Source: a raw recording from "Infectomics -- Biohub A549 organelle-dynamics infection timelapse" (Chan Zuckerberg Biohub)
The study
Live A549 human lung adenocarcinoma cells carrying fluorescent reporters are filmed over time on the Mantis label-free and light-sheet microscope, with or without virus, to follow organelles during infection. With this marker the archive lists 30 dengue fields (MOI 5, five wells) and 6 uninfected fields (well C2).

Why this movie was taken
It is one field of that collection, not chosen for what it shows. The archive labels the well dengue virus, MOI 5, but this is doubtful: it may be an uninfected control. Left panel, fluorescence: green = SEC61B (endoplasmic reticulum); magenta = pAL40 (viral infection reporter). From general knowledge, not the record, such flavivirus sensors are anchored in the endoplasmic reticulum and move into the nucleus once the viral protease cuts them. Right panel: label-free phase of the same field, one plane. 67 frames, 30 min apart, given as 3 to 36 h after infection; 0.227 µm per pixel. Fluorescence is a projection that may miss part of the cells' depth, shown at fixed contrast with gamma 0.7; the brightest parts can saturate. Bleaching, drift and focus are uncorrected. No clock or scale bar is printed.

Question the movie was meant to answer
Do the endoplasmic reticulum, the reporter's location and brightness, and the cells' shape and number change over these hours, and in which cells?

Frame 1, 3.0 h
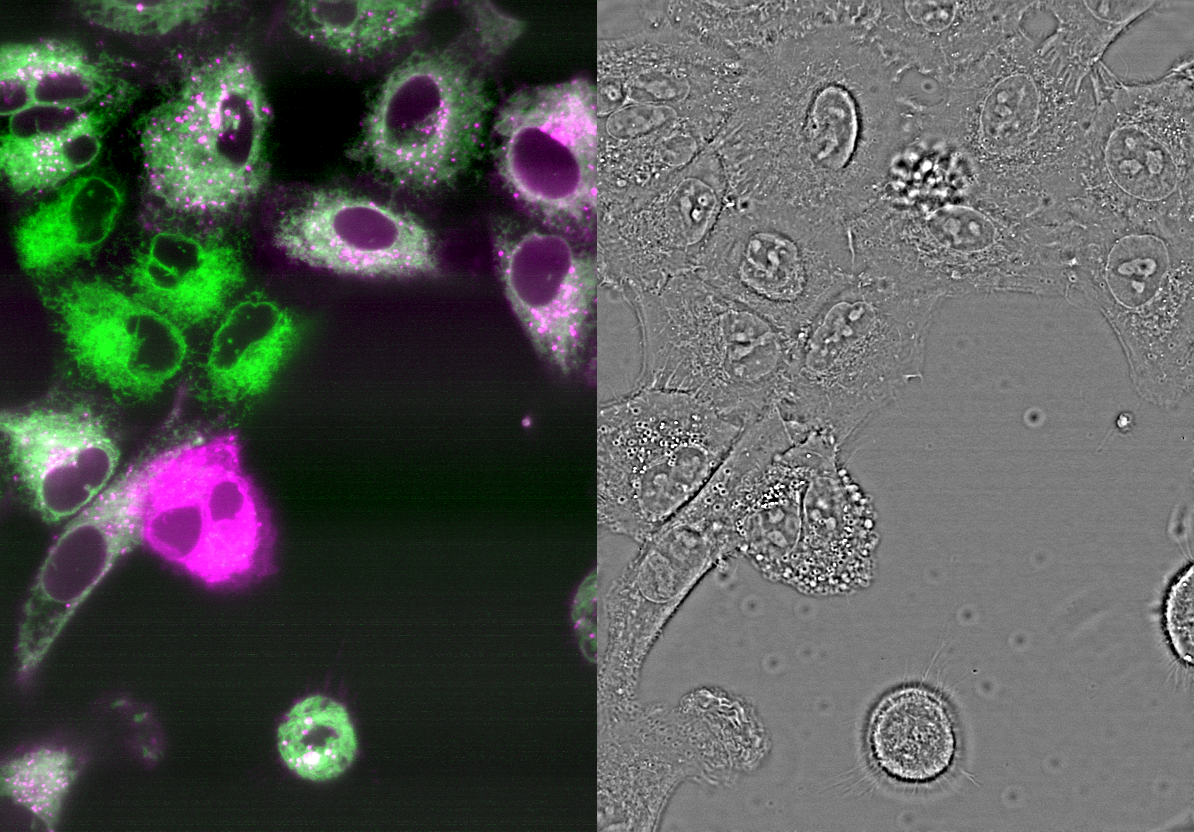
These A549 lung epithelial cells carry SEC61B, part of the channel that passes new proteins into the endoplasmic reticulum (ER). It outlines a continuous membrane system: the nuclear envelope, dense perinuclear ER and fine peripheral tubules, with folds of envelope reaching into several nuclei. Dengue virus is known to translate its polyprotein on this membrane and remodel it into replication sites. If pAL40 works like FlavER, an ER-anchored sensor that dengue protease releases into the nucleus from about 8 h [PMC9640912], the movie tests whether that happens and whether the ER and cell survival change with it.

At 3 h I see no convincing sign of infection, as expected this early, whether or not the well received virus. Most cells hold pAL40 in the cytoplasm over the ER and in puncta, perhaps lysosomes or aggregates, with only a faint nuclear haze. That haze is a baseline, possibly uncleaved out-of-focus signal or leakage. Expression is uneven: a cluster of SEC61B-bright cells has almost no pAL40 and could not report infection, while one vesicle-filled, apparently binucleate cell is overloaded, yet its nuclei remain darker than its cytoplasm. Spread cells border open substrate. One rounded cell keeps retraction fibres and a SEC61B-poor centre, probably mitosis; a second rounded cell, cut off by the edge of the view, has the same fibres and folded ER. A blebbed cluster among the spread cells is probably a dead cell's remains.

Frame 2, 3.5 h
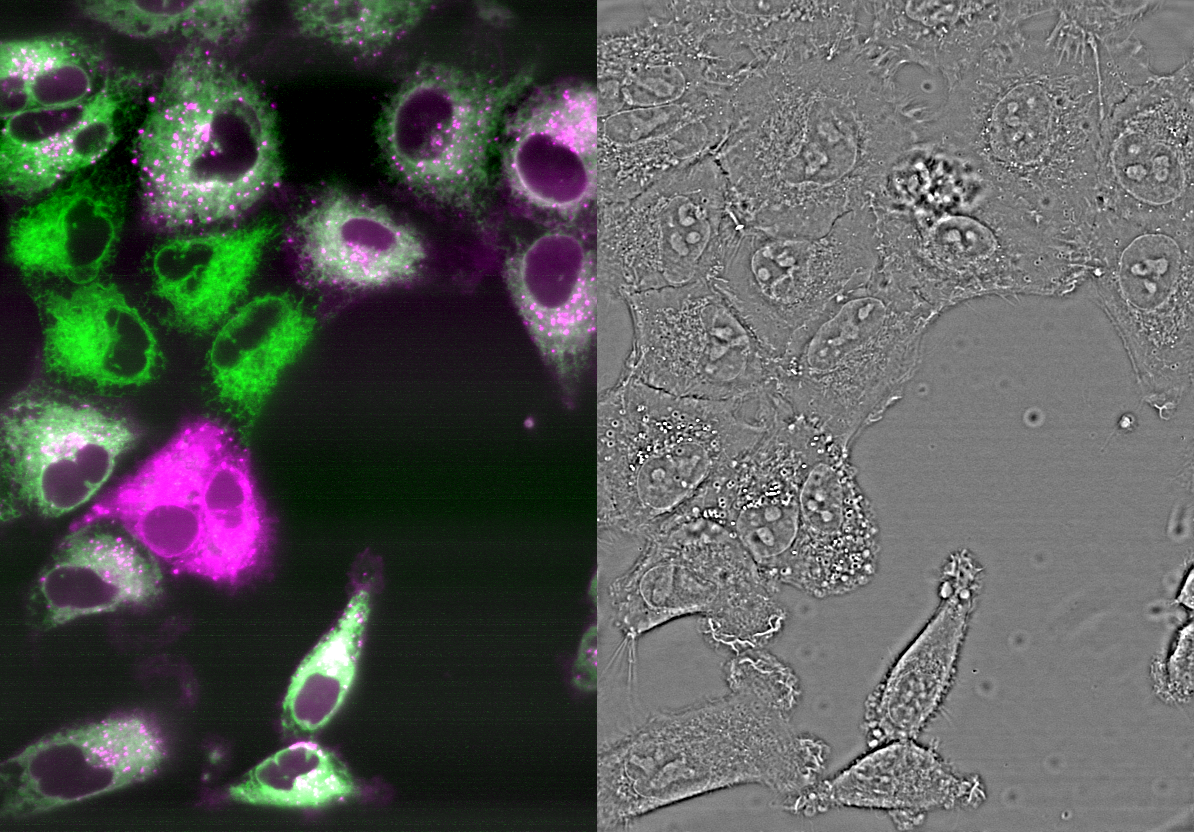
The rounded cell has divided, confirming that it was in mitosis. Within this half hour it went from a sphere with an ER-poor centre, probably where the chromosomes lay, to two adherent daughters, each with a clear nucleus rimmed by SEC61B. ER membrane is known to rebuild the envelope around the separated chromosomes, and here it is already closed enough to outline both nuclei. The daughters inherited pAL40 puncta and stay close at their inner ends while ruffles form at the far ends, so they are probably respreading and pulling apart. The second rounded cell, cut off by the edge of the view, is cleft into two bodies in the same half hour, so it is dividing as well.

The elongated cell beside the overloaded binucleate cell has withdrawn its long process and now ruffles toward open substrate; the binucleate cell has spread into part of the vacated space. This looks like ordinary motility.

pAL40 remains cytoplasmic and punctate, with no nuclear shift beyond baseline, so nothing yet indicates viral protease activity.

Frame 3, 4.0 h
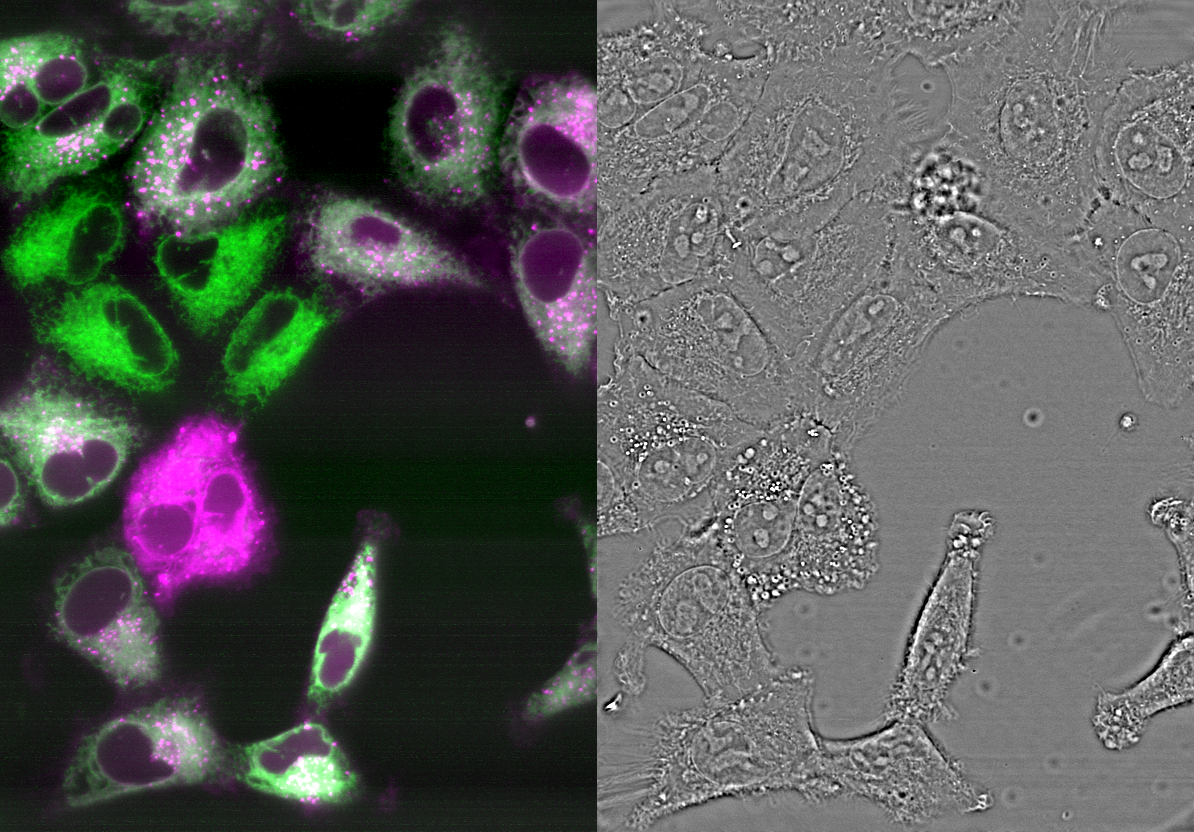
The two daughters are spreading and separating in different ways. One stretches into a narrow spindle led by a ruffle, with pAL40 vesicles gathered in its front half; the other flattens and meets a neighbour that has shifted toward it. SEC61B stops short of the leading ruffle, as expected where actin pushes membrane out ahead of the microtubules that carry ER tubules. Faint pAL40 does reach that ruffle, so some reporter may lie outside the ER, which could also contribute to the nuclear haze. At the side, the second pair respreads the same way, each daughter drawing its own ER toward a ruffled end that points away from its sister.

Neighbouring cells are also repolarising. The binucleate cell has pulled in its side extension, while the cell beneath it has turned its nucleus and replaced its ruffled front with a smoother edge. Beside the debris, a cell has extended along the gap margin. ER networks remain continuous, and pAL40 shows no new nuclear accumulation.

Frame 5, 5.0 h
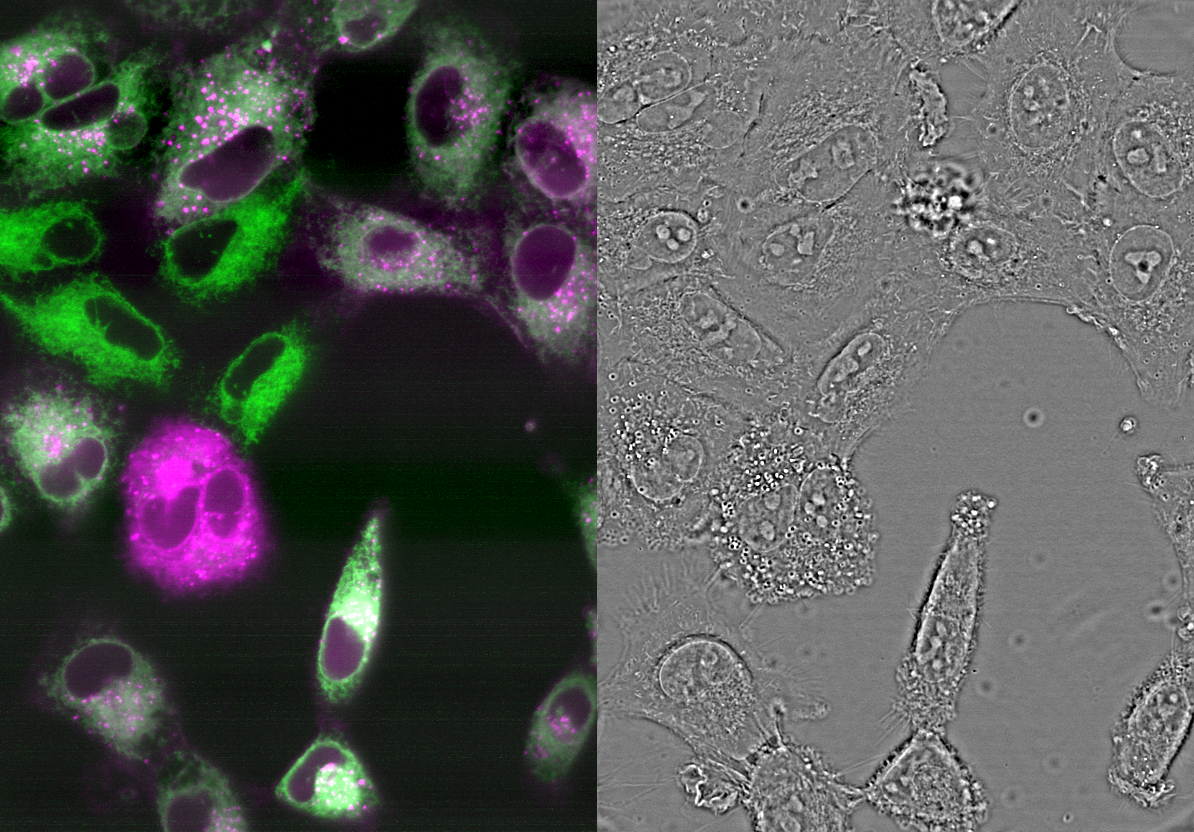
The A549 cells are still rearranging as motile epithelial cells, with no sign yet of an infection response. The small gap beside the debris widens slightly, then is replaced by a ruffled strip, probably lamellae meeting where ER does not reach. Beside the SEC61B-bright cluster, a pAL40-punctate cell lengthens and its nucleus swings obliquely, while the SEC61B-bright cell at the gap margin shifts most of its ER toward the overloaded cell. Below that cell, the neighbour pulls away, leaving fine processes, probably retraction fibres.

The daughters have not completed the separation I described earlier: the spindle-shaped one's rear still touches its sister, which has contracted into a compact triangle. I cannot tell whether a midbody still joins them. The spindle daughter's indented nucleus is now a smooth oval, consistent with post-mitotic nuclear expansion.

ER networks stay continuous, and pAL40 remains mainly cytoplasmic and punctate. Even the overloaded cell's nuclei remain darker than its cytoplasm, so protease activity is still undetected.

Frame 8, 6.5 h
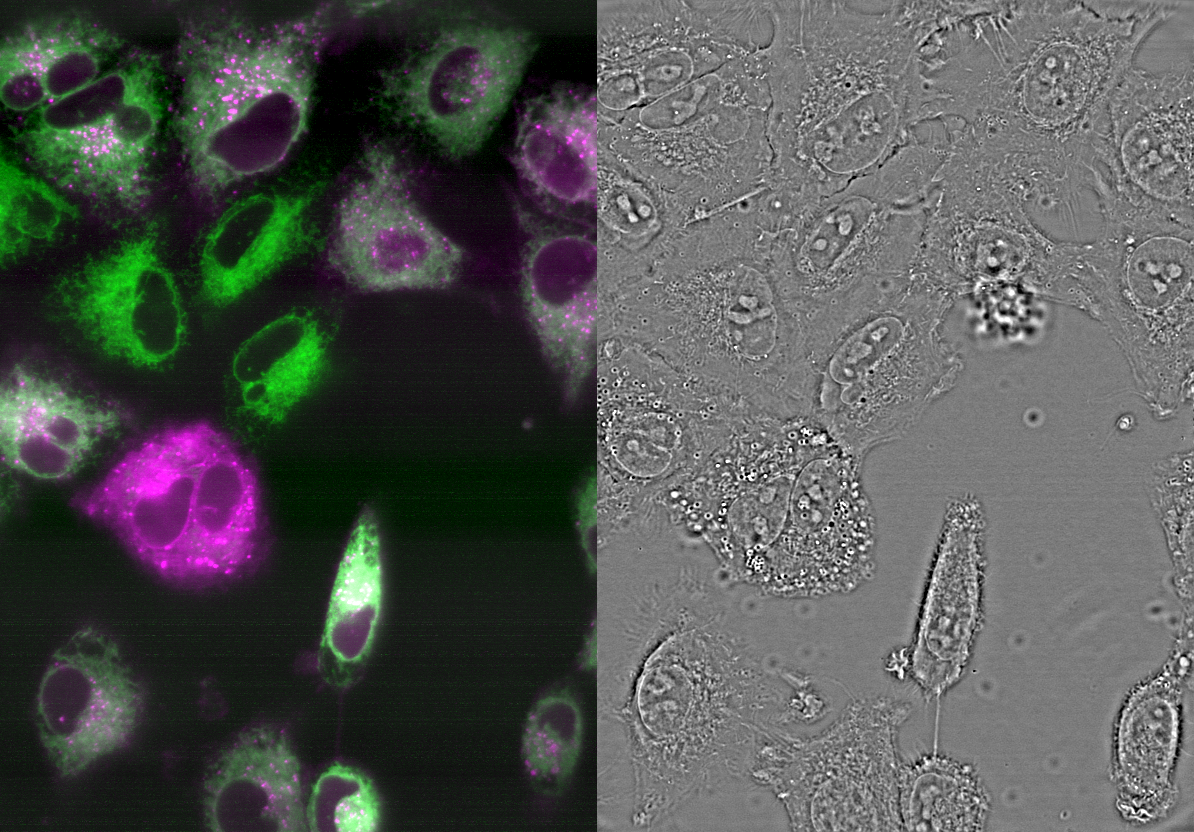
The daughters are finally pulling apart. They stay in contact through 6.0 h, then by 6.5 h the spindle daughter's rear has drawn clear of its sister, leaving one straight, thin strand under apparent tension. It could be a stretched midbody bridge, meaning abscission is incomplete three hours after division, or a retraction fibre; no distinct midbody settles it.

Other cells keep repolarising. The cell beside the debris sends an ER-containing tail along the gap margin at 5.5 h, withdraws it by 6.0 h, then spreads the opposite way. The debris shifts across this cell, so it probably rides on its surface rather than sitting among the cells as I first described. The SEC61B-bright cell at the gap margin has a small pocket at one nuclear end that becomes a distinct envelope-lined lobe, probably ordinary nuclear deformation.

The overloaded cell grows a pointed process and its pAL40 looks less saturated, probably from thinning or bleaching, while its nuclei stay darker than its cytoplasm. Puncta over the debris cell's nucleus are not diffuse nuclear entry, so protease activity remains undetected.

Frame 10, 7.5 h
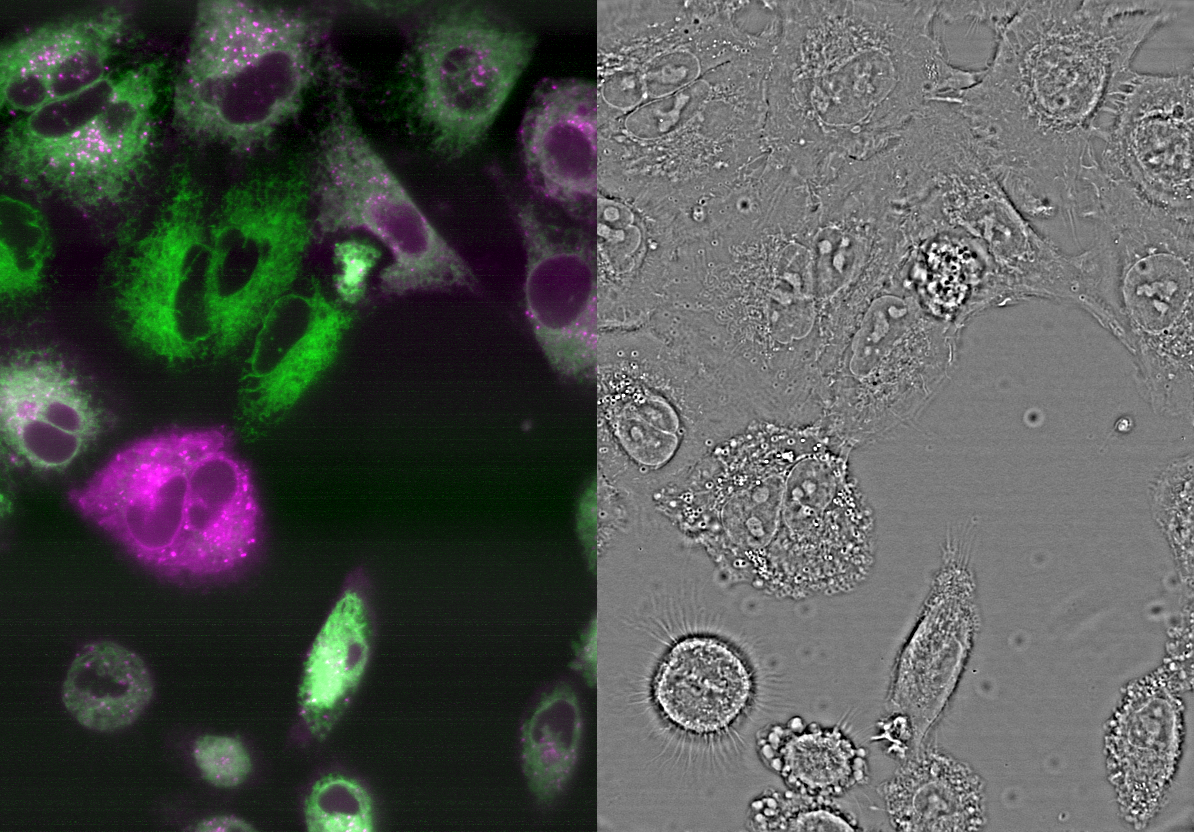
Two more cells enter mitosis, so these A549 cells are still cycling. The spread cell beside the compact daughter has rounded by 7.0 h with a bar-like chromosome plate, then separates into two blebbing bodies by 7.5 h. Such blebbing is common while the cortex contracts during cytokinesis, so this is probably division rather than death. The cell below the overloaded one rounds by 7.5 h on radiating retraction fibres, its SEC61B pushed away from the chromosome region.

The spindle daughter slides back toward its sister by 7.0 h and the taut strand disappears, so my "finally pulling apart" was premature; abscission stays unresolved. The nuclear lobe of the gap-margin cell also disappears, supporting transient deformation.

The debris now shows SEC61B and sharper phase, probably because it sank into the imaged depth, which fits a cell remnant carried above the layer. The cell beside it stretches into a triangle. Its nucleus has a smooth pAL40 haze, worth following but not convincing translocation; the overloaded nuclei stay dark.

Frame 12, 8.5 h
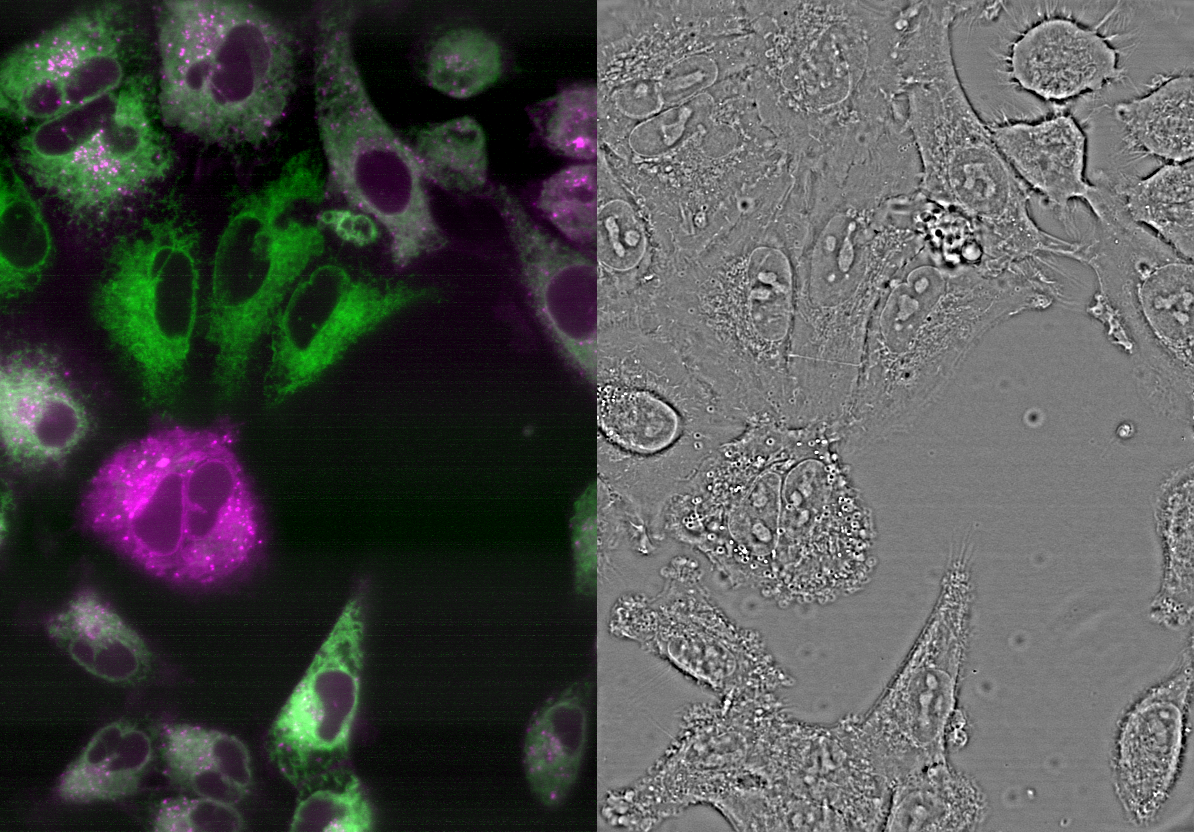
A wave of divisions passes through this layer. The cell rounded at 7.5 h has produced two separate daughters by 8.0 h, and the blebbing pair has settled into two more, so that blebbing was cytokinesis rather than death. By 8.5 h the blebs have largely gone and the cells are spreading, their nuclei rimmed by SEC61B, some lobed. A cell at the far edge rounds at 8.0 h and is two by 8.5 h. Its spread neighbour contracts and probably divides too.

These new nuclei exclude most pAL40. Had much reporter been cut, the nuclear-targeted fragment should re-enter as envelopes reform, so this weighs against strong protease activity. In the cell beside the debris, the nuclear haze has faded rather than built up, so it was not progressive translocation.

The two touching SEC61B-bright cells slide apart, while the gap-margin cell extends along the gap. The debris's SEC61B shrinks to small hollow rings, probably vesiculated membrane.

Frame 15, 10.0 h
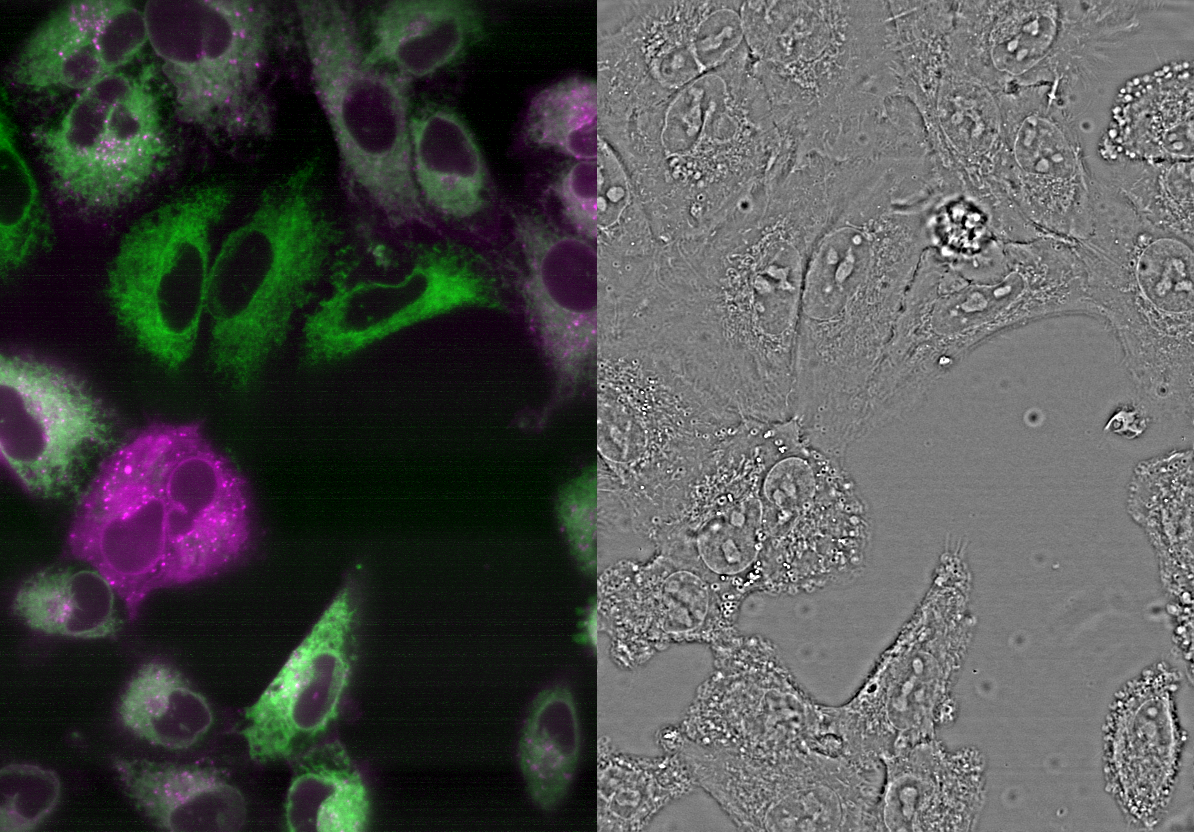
The cells that divided are re-entering interphase. The two contracted cells beside the far-edge pair flatten from 9.0 h and by 10.0 h are broad, each with an oval, SEC61B-rimmed nucleus, which supports the division I called probable. The new cells below the overloaded cell also spread and migrate apart, one now abutting its lower pole. Their enlarging nuclei still exclude most pAL40. In the overloaded cell, pAL40 outlines dark nuclei, as expected for reporter held in envelope and ER membrane, so protease activity remains undetected.

The SEC61B-bright cells that slid apart touch again, so that separation was temporary. The gap-margin cell lengthens along the gap, and its nucleus becomes concave where it faces the debris. The debris itself stretches through 9.5 h, with SEC61B brightening, then rounds up as SEC61B nearly disappears. My "vesiculated remnant" was too firm: neighbours may be pulling it, or it may be a compromised cell still contracting.

Beads line two far-edge cells, perhaps small blebs or vesicles, though focus may contribute.

